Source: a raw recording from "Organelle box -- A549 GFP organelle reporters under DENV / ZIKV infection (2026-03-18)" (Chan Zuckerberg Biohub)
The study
Live A549 human lung adenocarcinoma cells, each well carrying one GFP-tagged organelle marker, were imaged every 6 hours uninfected or after adding dengue or Zika virus. For this marker there are 9 dengue fields (well C4), 9 Zika fields (D4) and 17 uninfected fields (A4, B4).

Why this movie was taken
It is one field of the dengue well in a systematic collection, not chosen for what it shows. Left panel: GFP-tagged ATG101, a marker for autophagosome formation sites, as a spinning-disk maximum projection that may not span the whole cell depth (gamma 0.7, brightest parts can saturate). Right panel: label-free phase of the same field, one plane, reconstructed from brightfield. Both are grey; 0.353 µm per pixel. There are only 4 frames, at 0, 6, 12 and 18 h after the first; filming began a few hours after virus was added, dose not given. No channel shows which cells are infected. Cells can move, divide or detach unseen between frames. Bleaching, drift and focus are not corrected. Fields of one well may overlap and are not independent replicates.

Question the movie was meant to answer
In a well given dengue virus, do the distribution and brightness of GFP-ATG101, and the shape and number of the cells, change over 18 h, and how do they compare with the uninfected and Zika wells?

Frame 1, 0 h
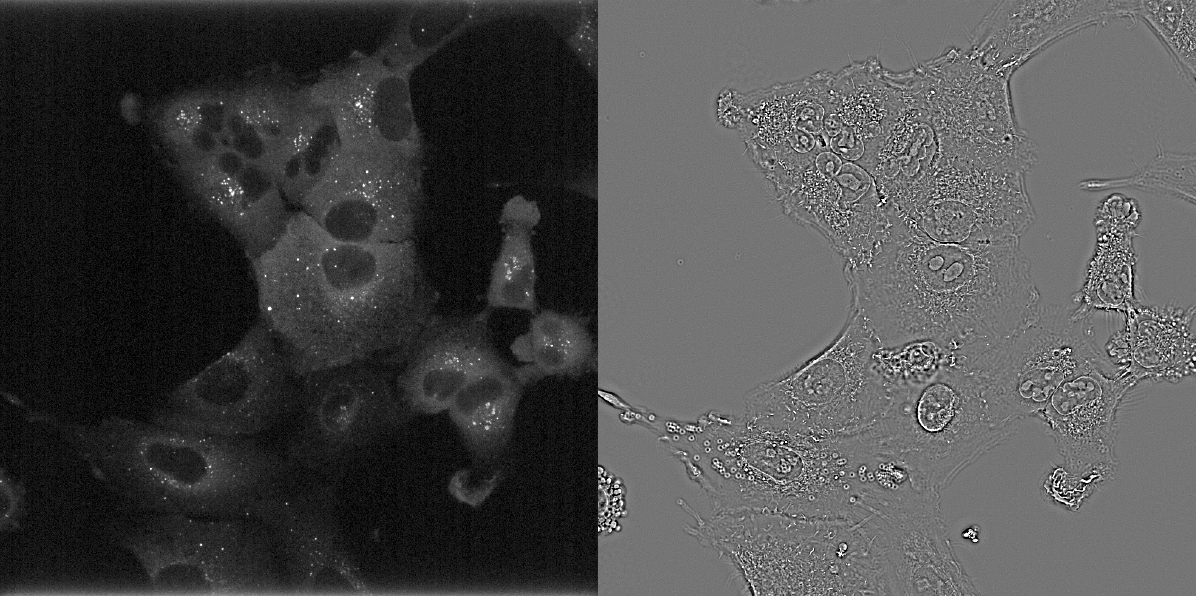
These A549 lung epithelial cells carry GFP on ATG101, the subunit that stabilises ATG13 in the ULK1 autophagy-initiation complex with FIP200. In other work, mTORC1 restrains this complex in fed cells; when it is activated, the complex gathers on the ER as brief puncta where phagophores form. Dengue virus replicates on remodelled ER and can induce autophagy and consume lipid droplets, so infection could change where ATG101 assembles.

Most ATG101 is now a diffuse cytosolic pool, weaker in the nuclei, and its level varies between neighbours. Several cells also hold puncta, some scattered and others crowded beside the nucleus. The small ones fit initiation sites, but the larger, partly ring-like granules in the clusters may be endolysosomes, tagged-protein aggregates or autofluorescence; a single time point cannot separate these or measure autophagic flux.

The cells form a spread, adherent island. Some in its upper part have several nuclei or one lobed nucleus, a few smaller cells at the edge bear bulging protrusions, and one elongated cell below is packed with refractile vesicles or droplets in phase. With only hours since virus addition and no infection marker, none of this can be attributed to dengue; it is the starting point for comparison.

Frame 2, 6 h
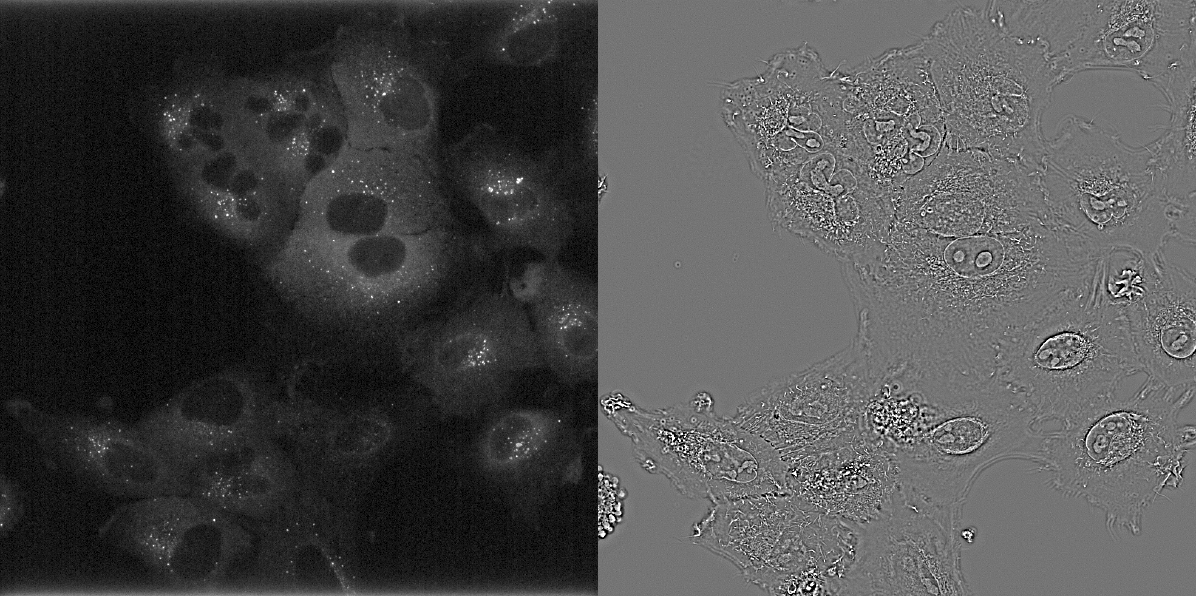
The smaller cells at the island's right edge are spreading and dispersing. Where narrow, blebbed cells and a close-set pair stood, phase now shows broad, flat cells with wide lamellae. They are probably the same cells, although six hours is too long to track each one. This looks like recovery of adhesion, perhaps after division or plating, rather than viral damage.

Their cytosolic ATG101 looks fainter, as expected when cytoplasm thins, though focus could contribute. Their coarse granules still crowd beside the nucleus and now stand out more. That contrast alone does not show new autophagy initiation, and clusters seen at both times resemble a perinuclear endolysosomal pool or aggregates more than brief initiation sites, though turnover between frames is unseen.

The droplet-packed lower cell has probably divided. Two cells now occupy its place, both crowded with dark-edged vesicles in phase and both with a granule cluster beside the nucleus, and one has several nuclear lobes. Droplets shared between daughters would explain the looser packing without any lipid consumption, although a neighbour moving in is not excluded. The two large central cells keep their diffuse pool and scattered small puncta, and the multinucleate or lobed-nucleus cells persist. No widespread cell loss is visible.

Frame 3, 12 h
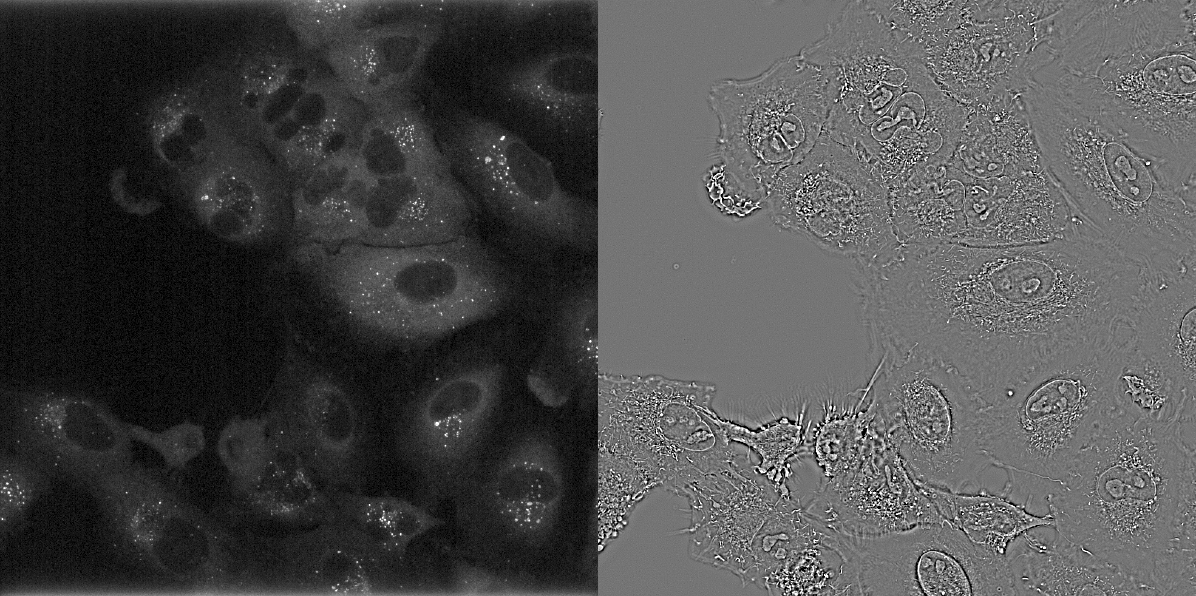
One of the two large central cells has probably gone through an abnormal mitosis. At 6 h it had a single smooth nucleus. The same territory, between the same two neighbours and with a similarly strong diffuse ATG101 pool, now holds at least three irregular, lobed nuclei, each with its own cluster of granules. A multipolar division or failed cytokinesis would produce this; the mitosis itself was not caught, it is unclear whether membranes separate the nuclei, and replacement by other cells is less likely but possible. Multinucleate cells also occur in uninfected wells, so this does not point to dengue.

Below, a cell with one large nucleus has disappeared, and two narrow cells face each other close to its former place, with spiky retraction fibres and mostly diffuse ATG101 with few puncta. They are probably new daughters beginning to respread. In uninfected wells, rounded or dividing cells have the same fibres and a mostly diffuse ATG101 pool, and in other work CDK1 represses autophagy initiation during mitosis [PMC7138195]. Migration or stress could look similar.

Elsewhere, cells at the upper right have spread across the cell-free gap seen at 6 h. The other central cell keeps small scattered puncta in a diffuse pool, and right-hand cells keep coarse perinuclear clusters. With no island-wide shift, there is no clear sign of coordinated autophagy induction, although brief initiation bursts would be missed.

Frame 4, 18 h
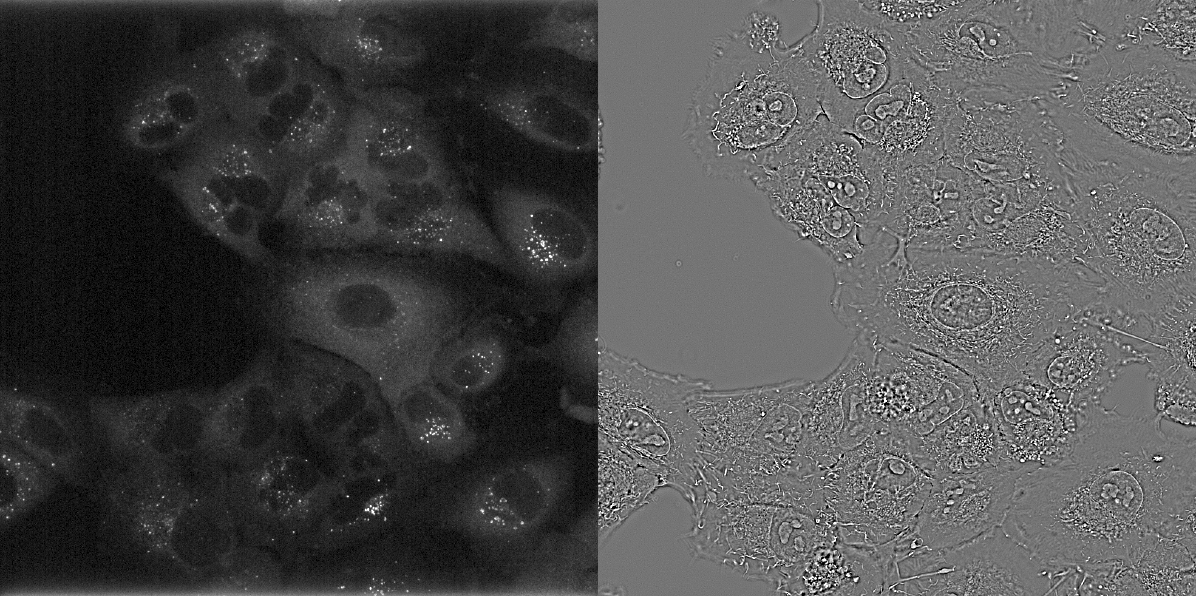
The lower part of the epithelial sheet has become more continuous. Where the two narrow cells with retraction fibres stood at 12 h, two broad, flat cells now lie side by side behind a smooth, concave free edge, as daughters respreading after division would. This fits better than progressive virus-induced detachment. An arched edge like this often carries contractile actin, but actin is not labelled here.

Two small, compact cells with small nuclei now stand near the large central cell, roughly where one spread cell with a larger nucleus stood at 12 h. They are probably its daughters, and each holds coarse granules near its nucleus. A dim cell or pair with several nuclear lobes lies near the former place of a cell with one smooth nucleus, so another abnormal mitosis is possible, but tracking is uncertain.

The central cell keeps its diffuse ATG101, somewhat dimmer, but its brighter scattered puncta have fallen by about half. Coarse granules elsewhere stay as bright as before, so general bleaching or whole-field defocus is an unlikely cause; fewer initiation sites would explain it, though local focus or cell height could contribute. Compact masses of refractile vesicles over two lower cells resemble masses already present in earlier frames and may be debris, so they say little about droplet use. Over 18 h, this field shows no uniform ATG101 response or widespread cell death.

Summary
ATG101 stabilises ATG13 within the ULK1 complex; in other work this complex gathers briefly on the ER to start autophagosomes. Dengue remodels the same ER and can alter autophagy.

At 0 h, ATG101 formed a diffuse cytosolic pool with two granule patterns: small scattered puncta in large central cells, and coarse clusters beside the nucleus in many others. By 6 h, broad, flat cells occupied the right edge where narrow, blebbed cells had been, and two vesicle-rich cells stood in place of one droplet-packed cell. By 12 h, one central cell's territory held at least three lobed nuclei, probably after an abnormal mitosis, and a narrow pair with retraction fibres had replaced a lower cell. By 18 h the pair's place held two broad cells, two small cells had replaced another, and the remaining central cell had about half as many bright puncta.

The coarse clusters were present throughout, which probably suits endolysosomes or aggregates better than brief initiation sites, although individual granules cannot be followed. The epithelium mainly spread, rearranged and, most probably, divided.

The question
Partly. ATG101 kept its diffuse, scattered and perinuclear patterns in all four frames. Its median brightness across the cell-covered area did not change; only the brightest cytoplasm dimmed, as it also did in three uninfected fields. Puncta stayed near 11 per 1,000 µm² of cell area throughout. Cells covered about 62, 73, 81 and 83% of the field at 0, 6, 12 and 18 h, without widespread loss; division probably contributed, but no mitosis was caught and entry cannot be excluded. Cell shape changed mostly through spreading and rearrangement.

In three uninfected fields, one Zika field and another dengue field, coverage also rose and puncta density (about 8 to 17 per 1,000 µm²) showed no sustained rise. The uninfected fields differed among themselves as much as from this one. These few fields show no dengue-specific change, but cannot exclude one: infected cells are not identified and six-hour gaps miss brief initiation bursts.

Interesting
1. Lobed or multiple nuclei occur in every frame, and one new case appeared between 6 and 12 h where a central cell had a single smooth nucleus. Multipolar mitosis or failed cytokinesis is probable for that cell; fusion could contribute elsewhere. Uninfected fields contain such cells too, so dengue is not needed. Membrane and DNA labels filmed every few minutes would test this.

2. Central cells with a strong diffuse pool carried small scattered puncta, whereas many neighbours carried coarse perinuclear clusters. After the probable abnormal mitosis, coarse clusters lay beside each new nucleus. The contrast could reflect expression level, nutrient signalling, cell-cycle stage or lysosome position; its meaning is uncertain. FIP200, LAMP1 and LC3 co-labelling, untagged controls, and starvation or ULK1 inhibition would distinguish initiation sites from other granules.

3. Droplet-like vesicles packed one lower cell at 0 h and two cells in its place at 6 h, perhaps inherited at division. Separate compact vesicle masses recur in several frames and may be debris, so droplet loss cannot be judged; confidence is low. A neutral-lipid dye with dengue NS3 or double-stranded RNA staining would test whether infection matters.

